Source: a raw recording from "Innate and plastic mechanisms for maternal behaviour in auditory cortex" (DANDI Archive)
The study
Virgin female mice can learn to retrieve isolated pups while co-housed with a mother and litter. The authors imaged calcium in excitatory or inhibitory neurons of the auditory cortex of female mice while playing pure tones, recorded pup distress calls, or calls morphed in tempo, to ask how much of the cortex's sensitivity to pup calls is innate and how pup experience and oxytocin shape it.

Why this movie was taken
It is one of many recordings across animals and sound sets, not picked for what it shows, so it may be uneventful. Mouse EV06 is a pup-experienced (co-housed) virgin female, C57BL/6; left auditory cortex, in vivo. Prototypical pup calls, with the most common interval between syllables, were played; sound times are not stored, so no change can be tied to a call. Single grey panel: two-photon imaging of a calcium indicator (type not recorded) in excitatory neurons; a cell brightens as calcium rises with firing. The clip runs 0 to 59.14 s, 232 frames at about 3.9 per second, cut from raw frames 973-1206 of 1220. Running mean of 3 frames (0.8 s), which blurs fast events; light smoothing; fixed contrast, gamma 0.7; enlarged 1.5-fold. Neither motion nor bleaching was corrected. Scale not recorded; orientation may be rotated or mirrored.

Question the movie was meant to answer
Which excitatory neurons, if any, change their calcium signal during a session of prototypical pup calls, and when?

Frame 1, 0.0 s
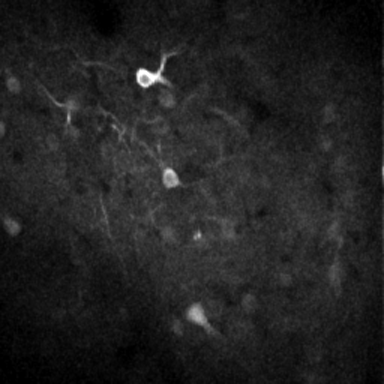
The field is a thin optical slice through the left auditory cortex of a living, pup-experienced virgin female, where a sparse set of excitatory neurons reports calcium. These cells, mostly pyramidal neurons in mouse cortex, receive sound-driven input from thalamus and from neighbouring cortical cells, on dendrites whose inputs are held in check by local inhibition. When a neuron spikes, voltage-gated channels admit calcium, and the indicator typically brightens within a fraction of a second and fades over about a second as pumps and buffers clear it. The recording asks which cells do this during a session of pup calls at their usual tempo, calls that co-housing can make meaningful to a virgin.

At the start, one neuron stands far above the rest, its cytoplasm and branching proximal dendrites bright around a darker nucleus, as expected of an indicator kept out of the nucleus. A central neuron is moderately bright, with a fainter nucleus, and a third has a more evenly filled soma and a thick tapering process. Other somata barely rise above the neuropil, through which thin dendrite segments pass. One frame cannot separate firing from indicator abundance or focal depth; the brightest cell may be active, or may simply express more indicator or be calcium-loaded. Only changes over time will tell.

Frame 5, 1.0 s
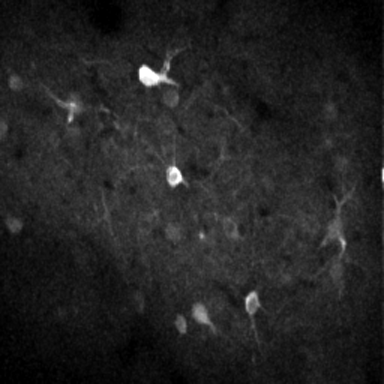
Several excitatory neurons probably fire within this second while the cortex shifts under them, so calcium entry and a small change of viewpoint are mixed. The whole field moves together by about a fifth of a soma's width, probably because the animal moves; motor behaviour commonly displaces the imaged cortex in behaving mice, in depth as well as sideways (PMC7318612). Yet the round cell just below the top neuron dims by less than a tenth, while the central neuron brightens by about half, a neuron below it roughly triples and sharpens into a ring with a long thin process, and a far-side neuron with forked processes and a branching neuron beyond the top cell each gain about half. Spikes admitting calcium explain such large, selective gains better than a slide in depth, which should also have changed the round cell.

Depth still contributes: oblique dendrites beside the central neuron fade as a thin one appears, and the tapering cell dims, though calcium clearance could do the latter. The top neuron, already very bright, rises a little more and its dark nucleus nearly fills in, perhaps as calcium reaches a little nuclear indicator, though display saturation may help hide it.

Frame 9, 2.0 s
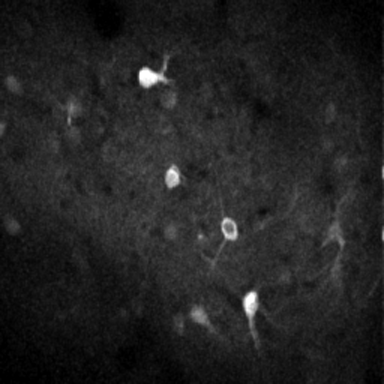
Two more neurons light up in sequence, and firing is the likelier cause. The bright lower neuron keeps rising, reaching half its climb by 1.3 s and about doubling over this second as its process thickens. A previously faint neuron between it and the central cell follows, reaching half its rise at 2.0 s: its cytoplasmic ring, thin upper process and forked lower process brighten together around a dark nucleus, as expected when a burst admits calcium to soma and dendrites. The 0.8 s averaging makes an abrupt onset look gradual.

The tissue moves only slightly now, and the round cell below the top neuron keeps its brightness, so a shared change in depth cannot account for rises this large. Some change in depth is still likely, because the central neuron's dark nucleus fills in and its fine dendrites drop out; its soma meanwhile begins to dim, as do the branching neuron and a small soma near the lower edge, consistent with calcium clearing after the previous second's activity.

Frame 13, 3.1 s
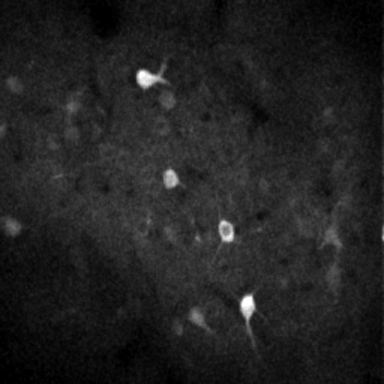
Calcium peaks in the ring-shaped neuron and begins to clear from several cells. The ring brightens until 2.6 s and then starts to dim, so its sustained brightness is the top of a transient, not a failure to decay; the lower neuron levels off near its own peak, though display saturation flattens it. The oblique dendrite beside the ring-shaped neuron, which appears to be part of its arbor, sharpens around 2.3 to 2.6 s and is nearly gone by 3.1 s, as expected if a thin branch clears calcium sooner than the soma. The top and central neurons both dim by about a fifth.

A soma at the near edge of the field, level with the ring-shaped cell, roughly doubles by 3.1 s, a further candidate for firing. The cortex slides part of the way back during this second, so the greying of the ring-shaped cell's nucleus may reflect depth as well as calcium reaching the nucleus. The round cell below the top neuron does not change, which makes depth a minor part of the brightness changes.

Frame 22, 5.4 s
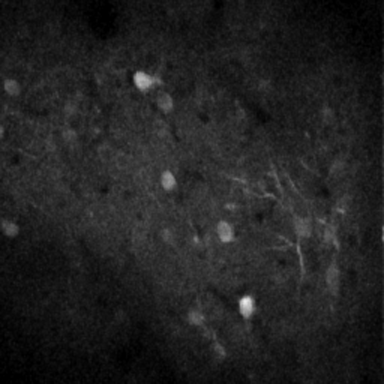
A neuron between the ring-shaped cell and the far-side neuron with forked processes probably fires and lights much of its dendritic arbor. Its branches more than double in brightness, reaching half that rise by 4.4 s, with oblique branches and a forked process on the opposite side clear by 4.6 s; its soma rises more slowly to 5.4 s. Backpropagating spikes would admit calcium to several branches at once. The soma stays dimmer than its dendrites, probably because the cell body lies out of focus.

The top, central, ring-shaped and lower neurons meanwhile all lose about a third of their brightness or more along smooth declines, as expected when pumps and buffers clear calcium after the recent bursts, and their thin processes vanish first. The near-edge soma peaks at 3.3 s and fades too. The round cell below the top neuron holds steady and the field moves little, so a shared change in depth is an unlikely cause of the dimming, although it may help to even out the nuclei.

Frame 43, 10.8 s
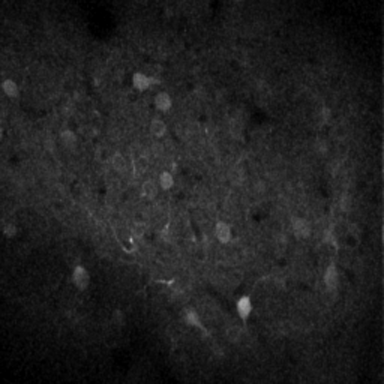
The bright lower neuron fires again on top of its fading signal. By 6.1 s its soma brightens sharply, and several thin dendrites light up with it; by 7.2 s most have faded while the soma stays bright, and the soma then dims through 9.7 s. Spikes that spread back into dendrites and open calcium channels would produce this pattern, with thin branches clearing faster because of their high surface-to-volume ratio. The ring-shaped cell keeps its position and outline, so a shared depth change is unlikely. The neighbouring arbor fades by 7.2 s while its soma stays faint and in place, consistent with decaying dendritic calcium.

Two further neurons join separately. A soma in the dark zone rises steeply at about 6.9 s and again near 9 s, and the tapering neuron nearly doubles between 6.9 and 7.9 s before fading over a few seconds. Their step-like onsets and slower decays look like calcium transients rather than drift, especially as the round cells do not change. Curved and short neurites at 10.8 s may be active branches of cells outside the plane, and new faint rings may reflect a little depth drift.

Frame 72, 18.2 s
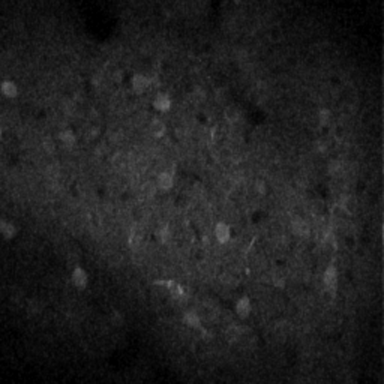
Three neurons fire within about a second, the clearest cluster of bursts since the opening seconds. The soma in the dark zone leads, doubling by about 11.5 s and lighting a thin process. The ring-shaped neuron follows at 12.0 s, its cytoplasm brightening sharply around a dark nucleus, with thin processes above and below; these are mostly lost by 13.3 s while the soma fades over about 3 s. The far-side neuron's soma and forked dendrites rise in the same fraction of a second and fade more slowly. Calcium entering during spike bursts and clearing first from thin dendrites fits, since the somata and their round neighbours hold position and brightness. Shared input could recruit these cells, but coincidence is possible.

The lower neuron dims steadily, probably clearing calcium. The near-edge soma brightens almost threefold at about 16.1 s, on its own, and then fades. Nearby neurite segments brighten and fade separately, perhaps as axons or dendrites of unseen cells. A brief blur just before 18.2 s suggests a small tissue movement.

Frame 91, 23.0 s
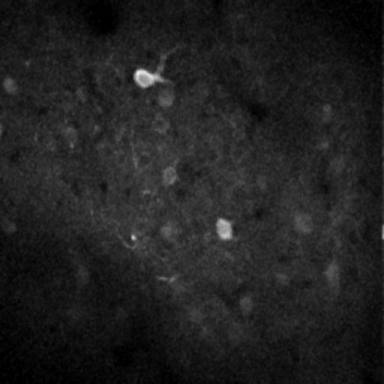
Two excitatory neurons most likely fired bursts within the same 0.7 s, the clearest paired onset so far. Between 18.2 and 18.9 s, the top neuron and the ring-shaped one jump from faint to very bright around greyer nuclei, about fourfold by 19.5 s, lighting their dendrites, while most neighbours stay faint and in place. Shared input could recruit both; chance overlap remains possible. The neuron that lit its arbor near 5 s brightens weakly from the same moment, so the group may be larger than two.

The ring-shaped neuron's thin dendrites are nearly gone by 20.5 s, whereas its soma is still fading at 23.0 s. Its nucleus brightens by 19.7 s while its cytoplasm is still bright, perhaps as calcium reaches a little nuclear indicator.

The top neuron fades until 22.3 s, then brightens again by 23.0 s with a darker nucleus and clearer dendrites. Somata shift slightly then, but the cell just below does not brighten, favouring a second burst. The central neuron's modest brightening is less certain.

The top neuron's near-disappearance at 18.2 s shows that much of its brightness in the opening seconds was calcium.

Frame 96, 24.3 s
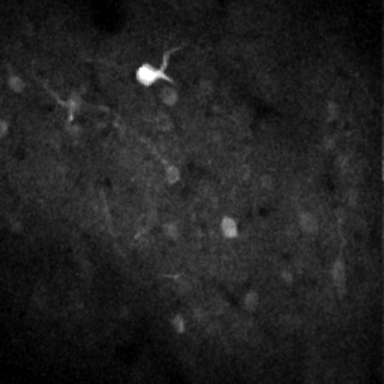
The top neuron keeps firing, or fires again, on top of the burst that began by 23.0 s. Its cytoplasm and dendrites brighten steadily to 23.8 s while the round cell below it barely changes, which strengthens the case for calcium entry rather than movement. Its nucleus then no longer stands out; calcium may have reached a little nuclear indicator, but display saturation could also hide it.

The cortex meanwhile shifts by up to a quarter of a soma's width. Two further cells rise during the shift: a small soma near the lower edge, about fourfold by 24.1 s, and the branching neuron beyond the top cell, which more than doubles by 24.3 s. A long oblique dendrite running from it toward the central cell lights with it and probably belongs to it. Firing is likely in both, because the round cells hold their brightness, but movement into the plane cannot be excluded. The central neuron brightens briefly to 23.6 s and is dimming before the shift peaks, which suits a small calcium transient better than depth. If movement or arousal excites some cells, the shift and the firing could share a cause. The ring-shaped neuron dims slightly, consistent with continuing calcium clearance.

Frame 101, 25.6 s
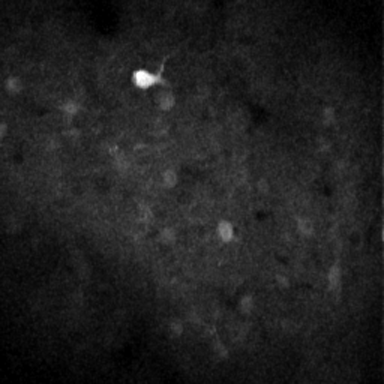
The cortex slips back toward its earlier position, and calcium mainly clears. The small lower soma has been dimming smoothly since 24.1 s, before the field blurs at 25.3 s, and has lost about half its gain by then; that favours a calcium transient over a trip through the focal plane. The branching neuron peaks at 24.6 s and then loses its forked processes while its soma stays well above its earlier level, consistent with thin branches clearing first, although the blur at 25.3 to 25.6 s adds to the loss. The long oblique dendrite between it and the central cell fades at 24.6 to 24.8 s, and the central neuron returns to its resting brightness.

Tiny bright puncta that emerge on the far side of the central cell from 25.1 s, and a neurite near the small soma, are more likely to be structures carried into the plane.

The top neuron's soma stays very bright, so its calcium remains high after its recent firing, although display saturation may hide a decline and the dip at 25.3 s coincides with the blur. Its dendrites shorten, through faster clearance, movement, or both. The ring-shaped neuron dims as its outline changes from angular to oval.

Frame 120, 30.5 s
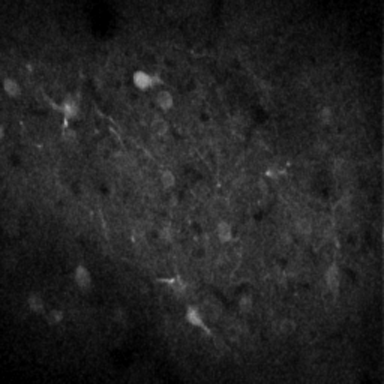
Three excitatory neurons fire one after another over about 2 s. The dark-zone neuron rises more than fourfold to 28.2 s. The tapering neuron follows, about fourfold with its half-rise at 28.2 s, and lights its long tapering process together with a thin process running from its other end, as spikes spread into dendrites and admit calcium. The branching neuron comes last, doubling between 28.9 and 30.5 s with a long thin dendrite and a short process. Round cells hold place and brightness throughout and the tissue is nearly still, so drift is an unlikely cause. Two oblique neurites running toward the central neuron light with the branching neuron, along the line of the dendrite that lit with it at 24.3 s, so they are probably its branches rather than those of unseen cells; the central soma itself does not brighten.

The dark-zone soma has already lost much of its gain by 30.5 s, and the tapering cell's process has shortened while its soma stays lit, as expected if calcium clears fastest from thin branches.

The top neuron brightens once more to 26.1 s as the tissue resettles, through renewed firing or a return of the soma's middle to the plane. It then dims over about 4 s and loses its dendrites, consistent with calcium clearance. The ring-shaped neuron keeps fading.

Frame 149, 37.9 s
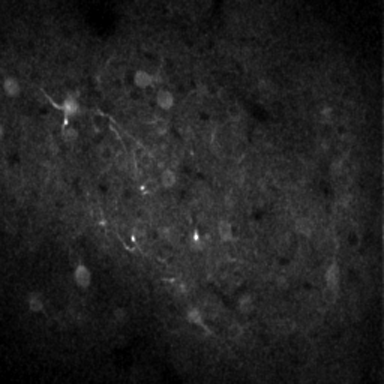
The branching neuron clears its calcium and then fires a second burst. It dims smoothly to half its brightness by about 35.8 s, losing its thin dendrites first, then more than doubles, with its half-rise at 36.6 s, as its dendrites and the oblique neurites return along the same paths. A drift out of the plane and back would not be expected to give a slow decay followed by a fast rise, and the round cells nearby change by only a few per cent. The dark-zone and tapering neurons also decay over these seconds, but each begins to rise again only at about 37.5 to 37.9 s, a second after the branching neuron, so these are separate bursts rather than one shared change in depth. A small sideways shift near 34 s leaves the round cells unchanged.

The top neuron dims steadily and does not recover, which fits continuing calcium clearance. A chain of neurite segments beside the central neuron appears at 33.0 s and is gone by 34.3 s, perhaps a brief dendritic or axonal calcium rise. A compact bright spot beside the ring-shaped neuron brightens about threefold, abruptly, by 35.3 s; it is probably an active process crossing the plane.

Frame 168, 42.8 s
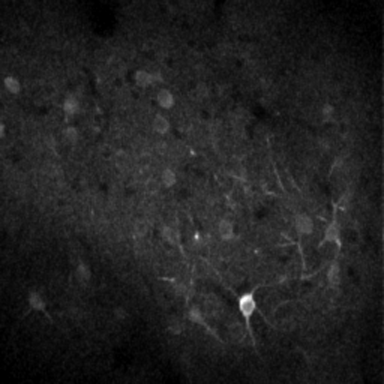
A neuron beside the cell with the tapering process almost certainly fires a strong burst, among the clearest in this recording. Its soma is faint at 41.2 s, shows a modest ring at 42.0 s and is very bright by 42.8 s, with thin dendrites lit in several directions while the tapering cell and nearby round somata hold place and change little. Calcium entering as spikes spread back into the dendrites would explain this. A branched neurite farther out lights almost together with it, but it surrounds the faint soma that lit its arbor near 5 s, so it probably belongs to that second neuron, firing at nearly the same moment.

About 1.8 s earlier the far-side neuron with forked dendrites brightens more than twofold to 41.2 s from near invisibility, then dims while its branches remain, probably as calcium clears. The onsets are sequential, so one shared input need not explain all three.

At the start of these seconds the dark-zone and tapering neurons complete a modest joint rise, peaking near 38.1 and 38.4 s, then decay. The branching neuron loses its long dendrites by 40.5 s and its soma fades slowly; with the round cells unchanged, calcium clearance explains these losses without depth drift.

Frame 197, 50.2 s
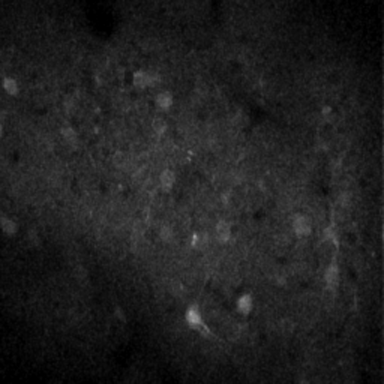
The tapering neuron fires a burst several seconds after its neighbour's. Barely visible at 47.6 s, its soma and process are bright by 48.9 s, almost four times brighter, while the neighbour's decay continues undisturbed. By 50.2 s the soma remains lit but the process has shortened, as expected when thin branches clear calcium first.

The neighbour loses most dendrites by 44.0 to 45.3 s, then its soma fades gradually through 50.2 s. Its nucleus blends with the cytoplasm, perhaps through calcium reaching nuclear indicator or slight defocus. The delay between these bursts argues against simultaneous recruitment.

Three other cells act at their own times. The neuron with the arbor peaks near 43.5 s in its dendrites and 44.3 s in its soma, and its branches rise again at about 46.3 s. The far-side forked neuron rises by half at 47.1 s, and the near-edge soma almost fourfold at 47.6 s. Because these onsets differ and the round cells stay constant, repeated firing is a better account than tissue moving through the plane. The compact spot more than doubles into two puncta by 46.6 s, then dims, perhaps reflecting calcium in a small process.

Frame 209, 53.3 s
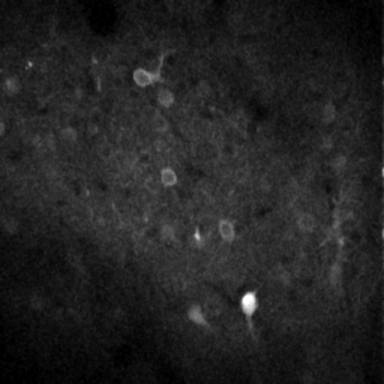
The neuron beside the tapering cell fires a second strong burst about 8 s after its first. Its soma brightens by 50.7 s and is intensely bright by 51.2 s, with dendrites lit in several directions while nearby somata hold their outlines. Spikes spreading back into the dendrites would admit this calcium. One long dendrite again lights with it and reaches thin neurites near the far side, but the branched arbor seen at 42.8 s stays dark, which confirms that the arbor belongs to another cell. Most thin branches fade by 52.2 s while the soma stays bright, though display saturation could hide its early decline. The tapering neuron keeps dimming, so it is not recruited again.

The compact spot more than doubles at the same moment as the burst and dims by 53.3 s. It may be a process with related activity, but no clear connection is visible.

Tissue movement then blurs the field at 52.7 s. By 53.3 s the top, central and ring-shaped neurons all show crisp cytoplasmic rings around dark nuclei, the top one about twice as bright as at 52.2 s and the others brighter by a quarter or more, while the round cell just below the top neuron barely changes. A joint calcium rise is probably beginning in all three, with refocusing adding to their sharpness.

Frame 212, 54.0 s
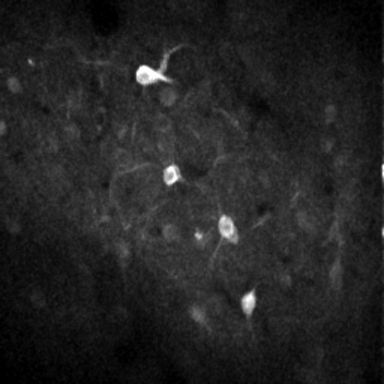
Three excitatory neurons, the top, central and ring-shaped cells, almost certainly fire together, the strongest joint activity in this recording. Their cytoplasm brightens at each step from 53.3 to 54.0 s, about threefold, far beyond the rings already seen, while the round cell just below the top neuron stays dim and the tapering cell fades slightly. Thin processes above and below the ring-shaped cell light up by 53.5 to 53.8 s, as do curved neurites around the central cell, consistent with spikes spreading into dendrites and admitting calcium.

The rise starts as the tissue begins to shift, so shared input, or a common state change such as arousal with movement, could recruit all three. In other work a subset of excitatory auditory cortex neurons is active with brief spontaneous whisking and body twitches (PMC13326863). The averaging hides which cell led.

A second lobe beside the ring-shaped soma at 54.0 s probably comes from a brief jolt blended in by the averaging, not from another cell. The neuron that burst at 51.2 s dims, probably clearing calcium.

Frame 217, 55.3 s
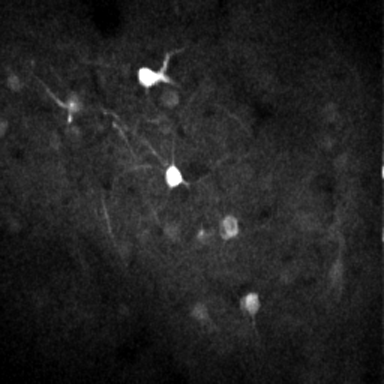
The three jointly active neurons now diverge, and a fourth joins. The central neuron probably keeps firing: its soma brightens until ring and nucleus merge by 54.8 s, and fine dendrites emerge from several sides while the round cell below the top neuron stays dim. Spikes spreading into the dendrites would admit this calcium. The top neuron also stays intensely bright, but in both cells display saturation hides the peak and may account for the lost nuclear contrast.

The ring-shaped neuron instead dims from about 54.3 s and loses its lower process, as expected if its burst ended sooner and calcium is clearing. A shared trigger could thus leave different firing durations. The neuron that burst at 51.2 s keeps dimming; the second lobe beside it probably reflects a brief jolt blended by the averaging.

The branching neuron beyond the top cell, level with the round cell, rises from near invisibility at 53.8 s and has more than tripled by 55.3 s, with its forked processes and the oblique neurites that lit with it near 30 and 38 s. It sits where it fired before, so a new burst is likely, starting about 1 s after the other three, though the shifted plane may help to show its branches.

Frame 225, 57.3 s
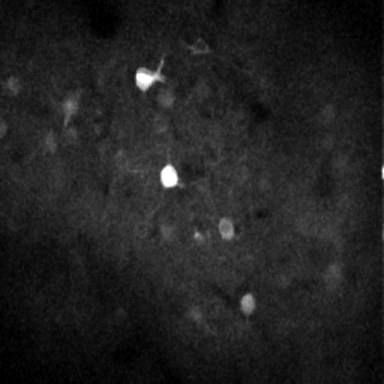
The central neuron's calcium stays high while the cortex slips sideways and the other cells begin to clear. Between 55.6 and 56.1 s, the fine dendrites around the central cell and a separate neurite farther off vanish together, and a dim soma appears nearby. Faster calcium clearance from thin branches could add to this, but different faint neurites emerge by 57.1 to 57.3 s, which points to depth. The central soma remains largely saturated, so continued firing and slow clearance cannot be told apart.

The top neuron loses some brightness by 57.1 to 57.3 s, with a grey edge returning and its forked dendrite shortened, probably as calcium begins to clear. The ring-shaped neuron keeps dimming, as does the neuron that burst at 51.2 s, whose second lobe is gone.

The branching neuron beyond the top cell brightens to about 56.3 s, then loses much of that gain within a second and becomes a diffuse smear without its long process. Its smooth rise fits a calcium transient; the fall coincides with the slip, so clearance and defocus both contribute. A small angular outline beyond the top neuron, new at 57.3 s, may be processes entering the plane.

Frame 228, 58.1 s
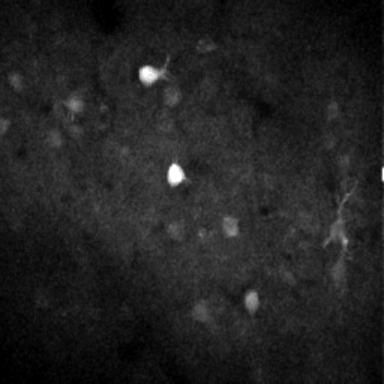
The cortex jolts sideways by about a quarter of a soma's width, and probably in depth, while the top and central neurons keep their calcium high. Somata across the field shift together, and both bright cells look doubled at 57.6 to 57.9 s, then single by 58.1 s. The averaging has blended old and new positions, so these are not new neighbours, and the brief second lobes at 54.0 and 55.3 s probably had the same origin.

The far-side neuron with forked dendrites emerges at 57.6 s and nearly doubles by 58.1 s. It was faint near 55 to 56 s, when the tissue was displaced almost as far in the same direction, so another burst lighting its dendrites is at least as likely as entry into the plane; its onset with the jolt leaves both open.

The ring-shaped neuron loses its ring, which suits a depth change on top of clearance, and the last neurites around the central cell vanish. The central soma is still largely saturated, though a smaller part of it than before the jolt; the top neuron is slightly dimmer. Clearance, depth or both could explain these losses.

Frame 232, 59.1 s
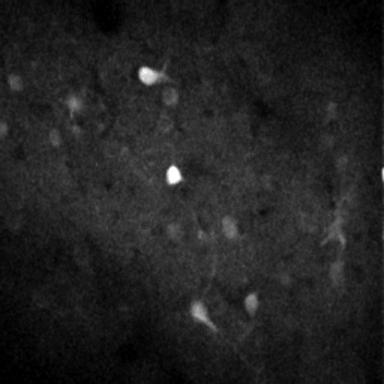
The tapering neuron probably fires again as the clip ends, about 10 s after its burst near 48.9 s. Its dim, diffuse soma and thick process brighten at each step from 58.4 to 59.1 s, about doubling, and a faint thin dendrite emerges from the opposite end, running toward the cells below the central neuron. Spikes admitting calcium into soma and dendrites would do this. Its neighbour, which burst at 51.2 s, holds position and dims only slightly, and the tapering soma had stayed dim at a similar displacement around 55 to 56 s, so position alone does not make it bright. The tissue is still settling after the jolt, however: the angular cell below the central neuron becomes oval and the round cell gains a clearer ring. Depth may therefore add a little, and the clip ends before any decay could settle it.

The far-side forked neuron loses much of its upper dendrite and dims slightly, through drift, calcium clearance or both. The top neuron dims, probably as calcium clears. The central soma is still saturated over nearly half its area and only slightly dimmer, so its calcium is still high.

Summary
Auditory cortex excitatory neurons receive thalamic and local cortical input, restrained by inhibition. When they spike, calcium enters soma and dendrites, then clears, generally faster from thin branches. Here a sparse set of neurons fired repeated bursts, mostly at different times. The clip opens with a cluster: the top and central neurons are already bright, the lower neuron (the tapering cell's neighbour) rises by 1.3 s and the ring-shaped neuron by 2.0 s. The lower neuron fired again at 5.9, 42.5 and 50.9 s (half-rise times); the ring-shaped neuron at 12.0 s and, with the top neuron, at 18.9 s; the top neuron again at 23.3 s. The tapering cell rose at 7.7, 28.2, 38.1, 48.4 and probably 58.6 s, the branching neuron near 24, 29.7, 36.6 and 54.8 s, the dark-zone neuron at 11.3, 27.6 and 37.6 s, and the far-side forked neuron at 12.0, 40.7 and 47.1 s. The top, central and ring-shaped neurons rose together at 53.3 to 54.0 s; the ring-shaped cell soon declined, whereas the central cell stayed bright to the end. Tissue shifted by up to about a third of a soma's width, mainly at 0 to 3, 23 to 27 and 53 to 59 s, but round cells beside the active ones varied by only about 4 to 6 per cent, so depth explains little of the large changes.

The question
Largely yes. At least ten excitatory neurons very probably changed their calcium, with steep rises, decays to half over roughly 1 to 3 s, and neighbours holding steady. The strongest cases are the lower neuron (42.5 and 50.9 s), the ring-shaped cell (12.0 and 18.9 s), the tapering cell (28.2 and 48.4 s) and the joint rise of the top, central and ring-shaped neurons (53.3 to 54.0 s). Among the frames above, 53.3 and 59.1 s show the contrast: the central cell goes from ring to saturated soma. Changes that coincide with tissue shifts, such as the branching neuron at 24 s and the forked neuron at 58 s, are less certain. Steady round cells need not be silent: in GCaMP6 mice, imaging detected under a tenth of isolated single spikes (PMC8060029). Without sound times, none can be called a response to pup calls, and one animal cannot show an effect of co-housing.

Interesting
1. The top and central neurons tend to rise together as the tissue shifts: here at about 23 s (weakly in the central cell) and 53.3 s. In two other recordings of this same field they did so again, near 15.5 and 38 s in one and 46.5 s in the other, while a shift of similar size in the first left both flat. So displacement alone does not brighten them, and movement or arousal may recruit them. In other work, running raises ongoing activity in many auditory cortex neurons (PMC10499203) and brief whisking twitches engage a subset of excitatory ones, often differently when a sound triggers the twitch (PMC13326863). The top and ring-shaped pair at 18.9 s had almost no shift. Recording running, face and pupil beside a calcium-insensitive marker, with sound times, would test whether calls act through movement.

2. The central neuron stayed bright for about 5 s after the joint onset, while the ring-shaped cell dimmed from 54.3 s. This could mean sustained firing, stronger recurrent input, or slower calcium clearance. The difference is fairly clear, its cause is not, because display saturation hides the peak. Unsaturated raw traces and cell-attached recording would separate spikes from clearance.

3. Adjacent cells act independently. The tapering cell and its close neighbour seem to take turns late in the clip, but the tapering cell also fires at 28.2 and 38.1 s with no neighbour burst between, and their rises are uncorrelated. Twice it follows the more distant dark-zone neuron by about half a second. Nearby cells may have different inputs or tuning, but so few events could align by chance. Longer motion-corrected recordings with repeated calls and tones, plus paired patch recording, would test this.

